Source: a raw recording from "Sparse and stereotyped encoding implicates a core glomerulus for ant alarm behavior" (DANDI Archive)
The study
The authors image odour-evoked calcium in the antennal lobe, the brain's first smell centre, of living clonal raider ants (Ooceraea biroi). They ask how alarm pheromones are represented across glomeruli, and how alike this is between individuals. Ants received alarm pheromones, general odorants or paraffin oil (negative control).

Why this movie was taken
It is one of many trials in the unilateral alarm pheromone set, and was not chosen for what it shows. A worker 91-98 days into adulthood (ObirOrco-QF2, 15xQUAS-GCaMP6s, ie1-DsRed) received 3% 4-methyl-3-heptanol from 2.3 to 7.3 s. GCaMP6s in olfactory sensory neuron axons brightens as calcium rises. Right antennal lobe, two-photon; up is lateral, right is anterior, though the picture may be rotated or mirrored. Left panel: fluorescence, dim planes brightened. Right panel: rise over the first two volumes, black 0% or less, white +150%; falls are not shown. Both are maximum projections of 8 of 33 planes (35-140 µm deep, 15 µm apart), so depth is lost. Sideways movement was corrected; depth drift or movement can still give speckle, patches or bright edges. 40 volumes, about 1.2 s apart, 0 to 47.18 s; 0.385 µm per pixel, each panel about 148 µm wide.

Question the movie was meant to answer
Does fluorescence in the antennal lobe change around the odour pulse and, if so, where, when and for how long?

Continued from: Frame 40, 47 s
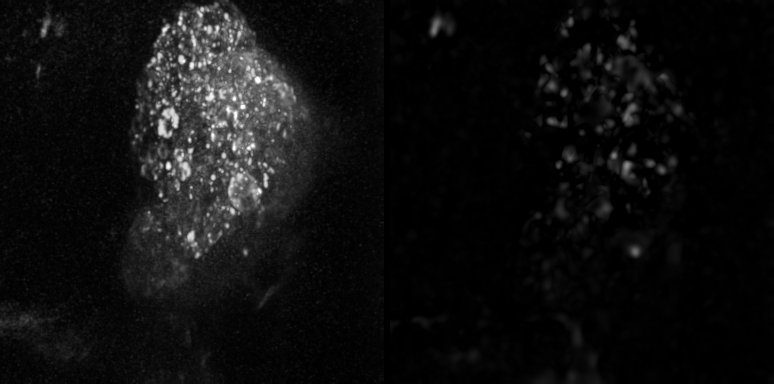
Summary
Olfactory sensory axons carry spikes from the ant's antenna to glomeruli, where calcium entry triggers transmitter release. GCaMP6s reports that calcium, so an active glomerulus should brighten after the odour arrives and then fade.

At rest (0 s) the axon terminals already formed bright puncta and partial rings, so brightness alone did not mean activity. By 2.4 s, too early for a strong odour signal, the tissue had probably shifted from its baseline depth. No glomerulus clearly filled with calcium during the nominal pulse (2.3-7.3 s).

Two rises began between about 7 and 10 s. A patch on the large knot's lateral rim, about 7 µm across, reached about 40% at 10 s and 60% at 21-23 s, then fell unevenly to 15-27% by 45-47 s. A curved patch on the anterior margin reached about 30%, then faded after about 24 s. A mid-lobe hook jumped to about 73% at 24 s and fell to 31%. Structures outside the lobe came and went until 47 s, so movement probably explains most other changes, including the repeated flashes posterior to the knot.

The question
Probably yes, weakly. The best candidate is the patch on the large knot's lateral rim, starting between about 7 and 10 s and lasting tens of seconds; the anterior curved patch is a weaker candidate. Confidence is moderate for the first and low for the second.

The 8, 10, 11 and 15 s frames are the key evidence. In this ant's 4-methyl-3-hexanol trial, the strongest glomerulus brightened between 6 and 8.5 s and took over 10 s to fade by half, while a notched patch rose beside the same knot. The same group takes volumes 9-14 as the response peak (PMC11265976), so absence at 5-6 s means little. Against this, the knot patch kept growing until about 21-23 s, movement disturbs it, and it was not clear in this ant's other 4-methyl-3-heptanol trial, where only a match for the curved patch stood out. A two-volume baseline makes weak signals hard to judge, and 25 planes are not shown. A paraffin-oil trial and all planes from this ant would help.

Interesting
1. The mid-lobe hook appeared about 15 s after the nominal pulse, then lost more than half its rise over about 20 s. This could be spontaneous firing in one receptor type; confidence is low, because a knot entering the section could look alike. Odour-free imaging with a calcium-insensitive marker in the same axons would separate calcium from movement.

2. Terminals form bright puncta and rings, including a ringed cluster on the lobe's posterior side visible from 0 to 47 s. The pattern is clear; its cause is not. Synapses may crowd at glomerular rims, or GCaMP6s may aggregate. Staining for GCaMP6s and a synaptic protein would tell these apart.

3. Strands and a rod outside the lobe repeatedly appear and vanish, while the lobe's lateral outline stays fairly steady. A cluster posterior to the knot tends to brighten when the rod is faint. Haemolymph pumping or muscle contraction may move tissues unequally; I am fairly sure of movement, but not of its source. Fast imaging with simultaneous recording of heart and muscle activity could identify it.

